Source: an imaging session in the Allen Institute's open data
# A motor cortex neuron that fired hardest when it could earn nothing

In this session a mouse could earn water by activating one neuron in its motor cortex. The neuron did that job on 65 of 81 trials, but most of its activity came at another time. After about a third of the drinks, the cell began firing and kept going for up to 40 seconds. The next trial could not begin until it fell quiet, so the cell that earned the rewards also held up the task for a fifth of the session.

Its neighbours put this in context. In this patch of cortex the reward was the beginning of a long sequence. Most cells quietened during drinking, different cells returned in a fairly regular order, and the rewarded neuron was among the late arrivals. The session shows no learning curve. It shows a circuit moving between states, some of which happened to suit the task.

## The circuit and the task

The upper layers of primary motor cortex combine input from sensory cortex, frontal cortex and thalamus, and pass it to the deeper neurons that project to the brainstem and spinal cord. A brain-computer interface bypasses that route by making one chosen neuron, the conditioned cell, the output.

Here 24 hand-picked cells, about 125 µm deep in layer 2/3, were imaged 19 times a second in a head-fixed, six-month-old male mouse. Its excitatory neurons carried the slow calcium indicator GCaMP6s. Activity is given as ΔF/F, the fractional rise in brightness over baseline, so 1.0 means twice as bright. "Firing" is inferred from that signal, which had no later correction for movement or for light from surrounding tissue. Six minutes of rest were recorded before the 21-minute task.

Each trial began with the water spout withdrawing and a tone sounding. Whenever the conditioned cell exceeded a threshold, about 0.6 ΔF/F, the spout stepped towards the mouth, faster for stronger activity. Nine steps, about 6 mm, within ten seconds made water available for a lick. Its stepping followed the conditioned cell closely (correlation 0.88, against at most 0.34 for any other cell). The spout then stayed where it was until the next trial, which required half a second of quiet from the cell.

The rig also commanded a blue light after every trial, typically for 2.4 seconds, starting 2.25 seconds after a reward or at the moment a missed trial timed out. The records call it photostimulation, and the mouse had been injected with an unnamed virus, so the light may have acted on neurons. Its target is not recorded. With no light-free trials, it could contribute to anything that followed a drink.

In the published version of this task, conditioned cells increased their responses about 2.2-fold over 40 trials while most neighbours changed little (Daie and colleagues, 2026, bioRxiv preprint). The measurements below all come from this one session unless credited to others.

## The conditioned cell stalled its own task

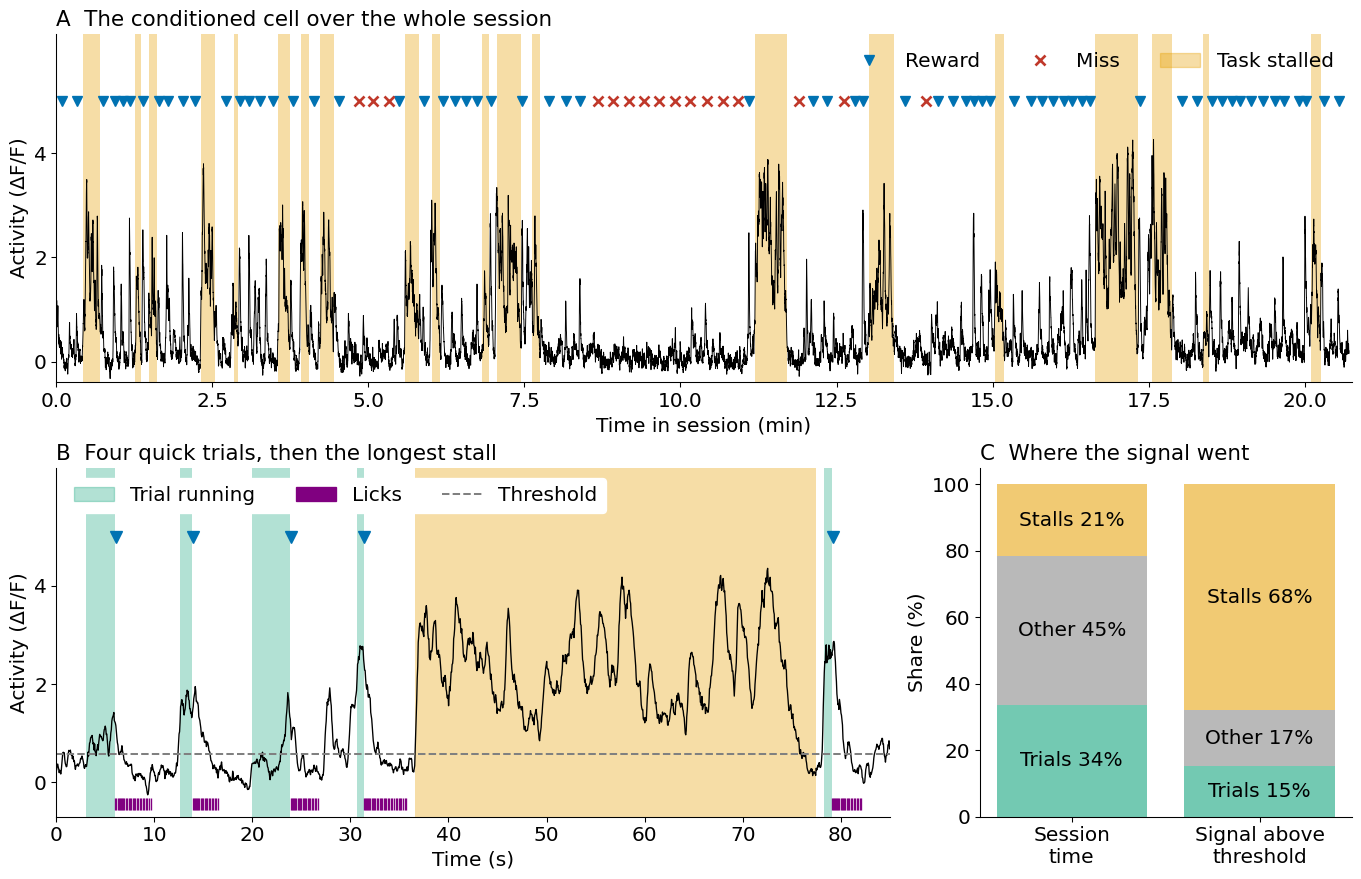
Twenty times, the conditioned cell delayed the next trial by more than three seconds. These stalls lasted a median of 9.5 seconds and added up to 266 seconds. They followed 20 of the 64 rewards whose aftermath was fully recorded, and none of the 16 misses, ten of which fell in one quiet spell. During stalls the cell averaged 1.66 ΔF/F, four times its average of 0.41 during trials.

Stalls took 21% of the session and contained 68% of the cell's signal above threshold. Trials, the only time that signal could move the spout, contained 15%. The rules exaggerate this contrast, because strong activity ends a trial but prolongs a wait. The rules cannot create the long episodes, however. At rest the cell stayed above threshold for at most 5 seconds, or 8 after allowing for a slightly dimmer image. In the task it did so for as long as 40.

The episodes were not the fading glow of the burst that won the reward. The cell fell almost to baseline during drinking and then started again, typically about five seconds after the reward. That is roughly when the blue light ended, but a rebound is unlikely: onsets did not shift with the light's duration, and at least six came while it was still on. Nor were the episodes licking or image movement. The tongue touched the spout six times in all 266 seconds, and the brain moved sideways only about 0.3 µm from one second to the next, against 1.3 µm during trials.

The cell therefore seems to be driven by a state that sometimes follows drinking. Daie and colleagues also saw activity after reward lengthen the wait between trials, by about a second on average as learning progressed. Here stalls appeared from the second trial onward. One guess is that the cell responds to a held posture, or to the spout parked beside the face. Another is that the mouse was repeating whatever had just brought water. Small paw or whisker movements could go unnoticed in these measurements.

## A loose group of neighbours joined the stalls

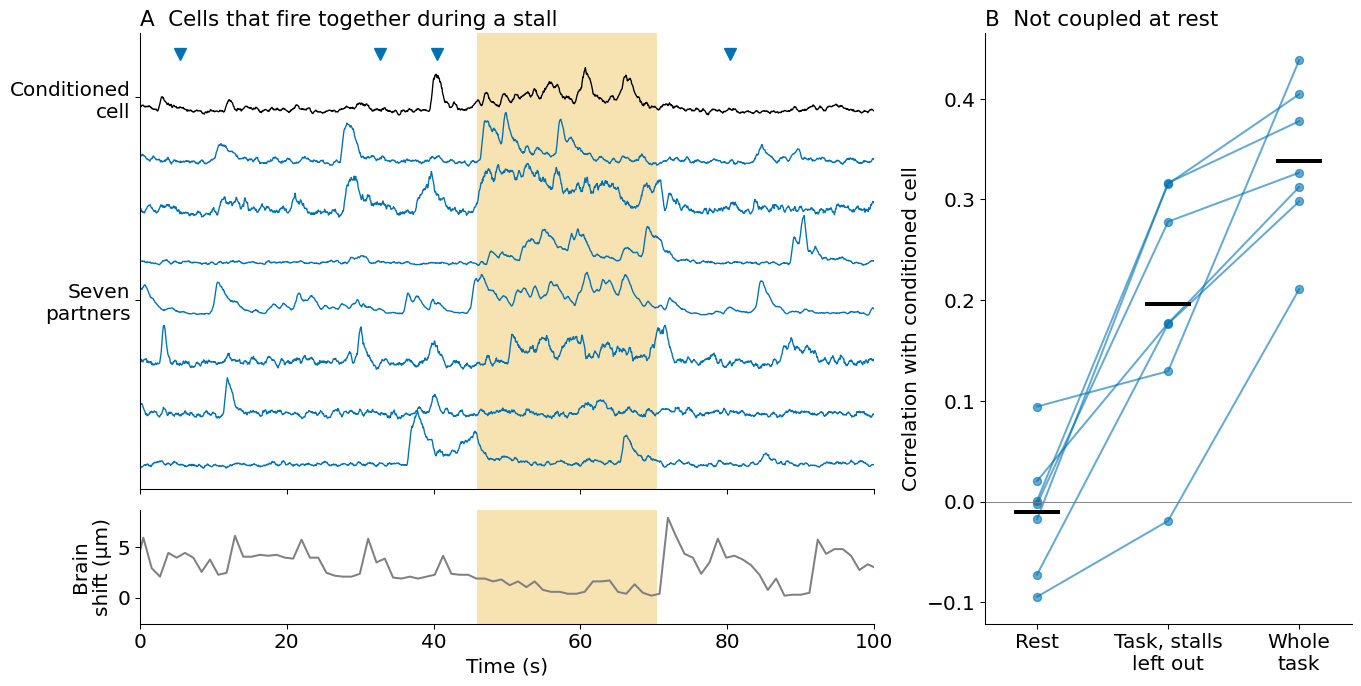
Seven of the other 23 cells were more active during stalls, at about two to four times their level at other times. Five cells were less active, which argues against a general brightening of the tissue. The pattern across cells repeated between alternate stalls (correlation 0.66), but membership was loose. Each partner exceeded its own average in only 10 to 15 of the 20 stalls, and partners came and went within a single episode.

At rest, these seven showed no coupling to the conditioned cell (mean correlation −0.01), although three of them hardly fired then. During the task the correlation was 0.34. Partners picked for firing in stalls are bound to correlate over the whole task, and the 0.20 that remained with the stalls left out partly reflects responses to the same trial starts and drinks. Within the stalls it was only 0.10. The cells were active in the same episodes, but hardly rose and fell together.

A shared input that is present during the task and absent at rest would explain this. Local wiring is not excluded, because six minutes of rest gave no repeatable picture of which neighbours were coupled to the conditioned cell. Some of the company may also be a coincidence of timing. In the first second of a stall only two of the seven were more active than at the same point after other rewards, so the rest might join any sufficiently long wait.

## Most cells quietened during drinking, then some returned in order

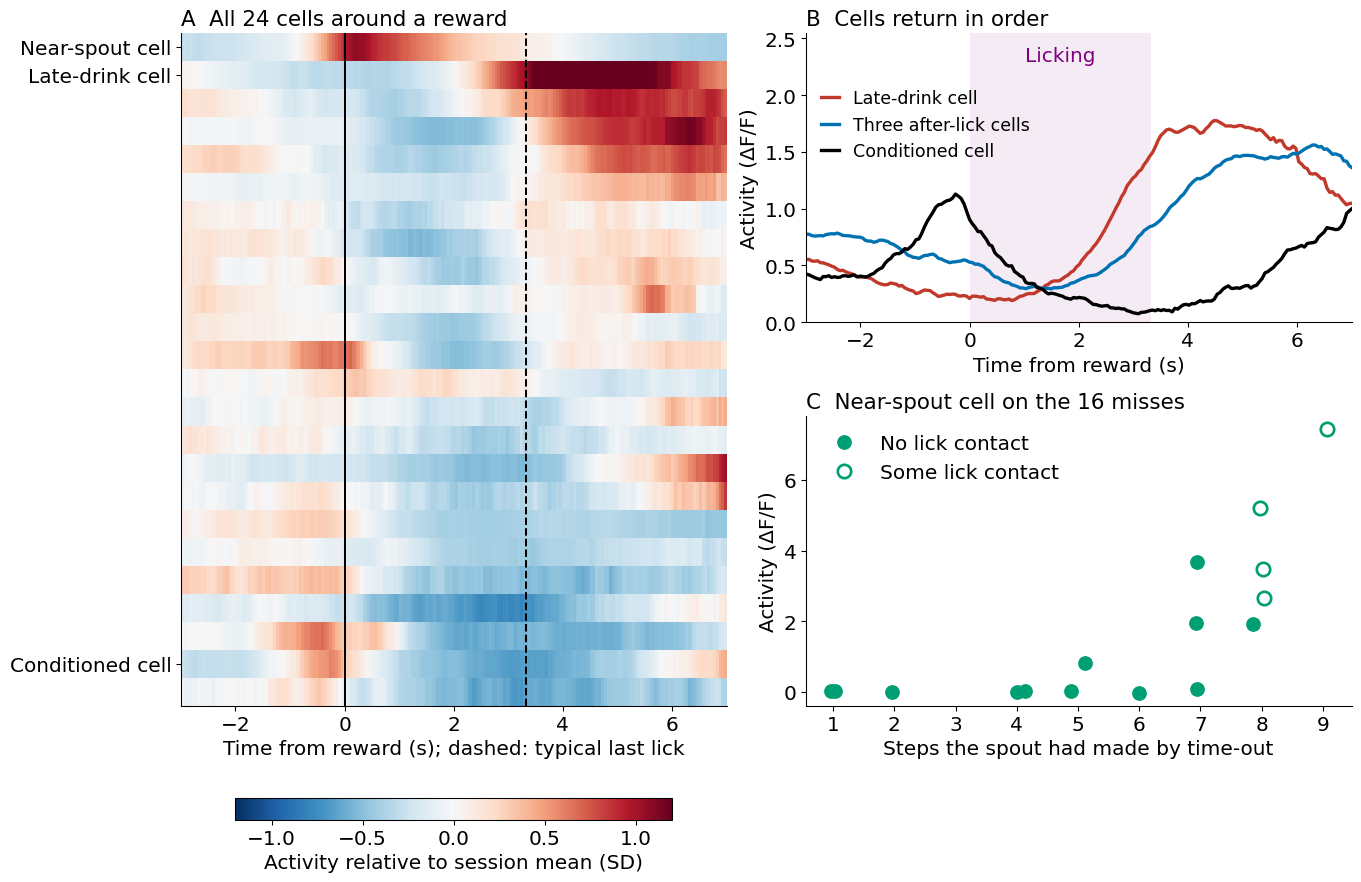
Each reward set off about 3.3 seconds of licking, at roughly seven licks a second. Between 1 and 2.5 seconds into the drink, 18 of the 24 cells were reliably below their session average and only one was above it. The typical cell fell to 43% of its average activity, and the dip was in place before the blue light. This was more than the decay of the response to the trial's start: on 30 slow trials, where that response was long over, 15 cells still dropped when drinking began. Brain movement accompanies licking and could account for about half of the dip, but nine of the 18 remained suppressed after discounting it.

The first cell to switch on usually did so while the mouse was still licking. This late-drink cell responded after 39 of 64 rewards, at a median of 2.6 seconds, with half of its onsets between 2.4 and 2.9 seconds. Its timing was unrelated to when licking stopped. It was nearly silent at rest and after misses, so it seemed to need the reward itself.

That onset falls suspiciously soon after the blue-light command. However, 8 of the 39 onsets came before the command, and the same command after a miss left the cell at 0.09 ΔF/F, against 1.73 after a reward. Light alone cannot explain the response, although light combined with reward might.

Three after-lick cells came next, at medians of 0.1, 0.2 and 0.6 seconds after the last lick. They loosely tracked the end of the drink, starting about 0.65 seconds later for each extra second of licking (correlations of about 0.35). The conditioned cell, on the occasions when it fired, followed roughly 1.8 seconds after the last lick without being tied to it, at about the same time as one of its stall partners. The order held on most single drinks where both could be timed. The late-drink cell led the after-lick group on 29 of 35, and that group led the conditioned cell on 18 of 24.

A plausible mechanism is that rhythmic licking, which is patterned in the brainstem, inhibits this part of cortex or withdraws its input. The returning cells could then reflect successive acts such as swallowing, closing the mouth and settling. Those assignments are guesses. There is precedent for signals that mark the end of a drink: cerebellar Purkinje cells change their firing ahead of the end of a lick bout (Gaffield and colleagues, 2022, eLife). Daie and colleagues describe motor cortex activity that rises after reward and lasts until the next trial, and liken it to movement preparation. This session suggests that such activity can contain several groups with different timing.

## One cell fired when water was almost within reach

The single cell that was above average during drinking looks at first like a reward cell. Its behaviour on missed trials says otherwise (panel C above). It began before the water arrived, and it fired just as strongly when the spout came close and no water followed. On the eight misses that ended seven or more steps in, including one whose ninth step came a moment too late, it averaged about 3.3 ΔF/F around the time-out. On the eight that ended farther away it averaged about 0.1.

Nearness alone was not enough either. The cell was silent during stalls (0.05 ΔF/F), when the spout sat at the mouth. It was also weak when the spout rushed in within two seconds, reaching 0.38 around the reward, against 2.32 when the approach took longer. On those slower trials its activity grew with the number of early licks at the approaching spout (rank correlation 0.67), averaging 2.7 with such licks and 0.9 without.

This near-spout cell may therefore fire with reaching of the tongue towards a target that is not quite there. Three near misses drove it without a single lick touching the spout, but attempts that fall short go unrecorded. It also produced five large bursts at rest, with no trial running, which fits a movement better than a signal of the spout's progress. Expectation of water remains another possible driver during the task.

## Fast trials depended on a starting burst, which could fail

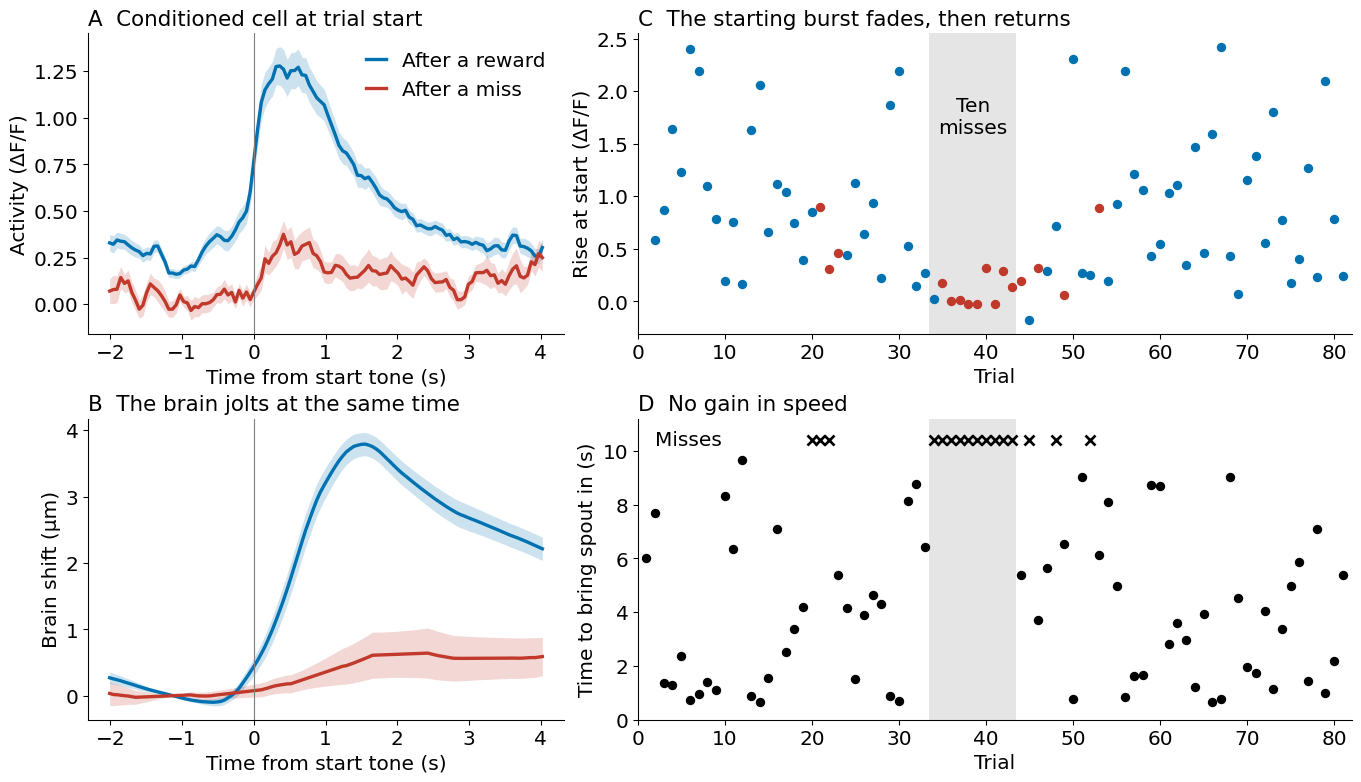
The conditioned cell had a second way of firing: a brief burst as the spout withdrew and the tone sounded. Nine of the 24 cells were raised at this moment. The burst was the useful part of the cell's activity. Since the cell drove the spout, its size largely set how quickly the spout arrived (rank correlation −0.83 with time taken, on trials following a reward).

The burst averaged 0.92 ΔF/F after a reward and 0.25 after a miss. All 24 trials completed within two seconds followed a reward. The mouse succeeded on 59 of 64 trials after a reward, but on only 5 of 16 after a miss. The cue differed too, since the spout left from the mouth after a reward and from partway out after most misses.

The mouse's body seems to have reacted in the same way. After a reward, the start of a trial shifted the brain sideways by about 4 µm, and after a miss it usually barely moved. Position was logged only about once a second, which smears this jolt in the figure. The jolt contaminates the signal, since six cells lost 21–29% of their brightness within about a third of a second, more abruptly than the indicator normally fades. Part of the burst could likewise be movement of the image. On trials after a reward, its size was unrelated to the sideways jolt (correlation −0.09) but weakly followed the shift in depth (about 0.3). The largest bursts, above 2 ΔF/F, far exceed those brightness losses. One guess is that the cell fires with a startle or orienting movement.

In the middle of the session the burst all but vanished, and the mouse missed ten trials in a row over 150 seconds. The conditioned cell's average activity during trials fell from 0.50 to 0.10. The group as a whole did not shut down: the mean across all cells was 0.44 during the streak and 0.45 outside it. Activity moved between cells instead. Eight neighbours fell below half their usual level, including those that normally followed a drink, while five more than doubled and two of these nearly tripled. One cell kept about a third of its response to the start of the trial, so the event was still reaching the circuit.

It is tempting to see a trap, in which a miss weakens the next burst and so causes another miss. That cannot be the whole story, because the burst had already faded on the three trials before the streak and on its first miss, all of which followed rewards. Outside the streak, the six bursts after a miss averaged 0.49, too few to show whether a miss matters in itself. A slow change in engagement may have lowered both the burst and the success rate. Mice are known to move between engaged and disengaged states lasting minutes, which can be predicted from pupil size and movement (Hulsey and colleagues, 2024, Cell Reports).

## Success did not require learning

The conditioned cell won the first 19 trials and the last 29, with all the misses in between. Neither its starting burst, nor its activity just before the spout arrived, nor the time taken on successful trials showed a trend across the session (all rank correlations within about 0.1 of zero). Over the first 40 trials, where Daie and colleagues found their gains, the burst actually shrank as the streak of misses set in. The median time was 1.4 seconds over the first ten trials and 3.7 over the last ten.

The threshold was forgiving, lying only about twice the frame-to-frame noise above baseline. Nine rewards came without any sizeable burst. Under a version of the spout rule that reproduces 77 of the 81 real outcomes, the cell's resting activity would have won 45–60% of trials. Its task activity, stalls included, would have won 75% with trials starting at random moments, close to the actual 80%. The task did add speed, since 30% of real trials finished within two seconds, against 4–7% expected from rest.

The late recovery should not be read as learning either. It only restored the opening success rate, and the cell's baseline had by then crept 11% brighter, nearer the threshold. A cell that succeeds from the outset probably gives the circuit little reason to change. Earlier training is unknown. Just beforehand the mouse had won only 3 of 25 trials in a run with no saved traces, but probably with a different cell in control, since the rig's saved settings select this one only after that run.

## The phase of the task was spread across many cells

Half a second of activity was usually enough to tell whether the mouse was in a trial, drinking, or waiting after a drink, but no one cell did this well. On held-out stretches of the session, where chance is 33%, a single cell was right 43% of the time on average and the best cell 52%. Eight cells reached 64%, sixteen 73% and all 24 reached 78%. Without the conditioned cell the figure was 77%.

Brain position alone gave 62%, or 71% with the second before and after included, a reminder that these phases are also different bodily states. With the share explained by position removed, the cells still gave 58%. Many cells are probably needed because each takes part in only some repetitions of its preferred phase.

The interface treated one neuron as a lever, but that neuron shared each part of its cycle with some of its neighbours: it burst when a trial began, fell quiet during drinking and often fired at length afterwards. The task rewarded the first of these and was held up by the last. Whether further training would shorten the long episodes, or move them into the trial, cannot be told from one session in one mouse.

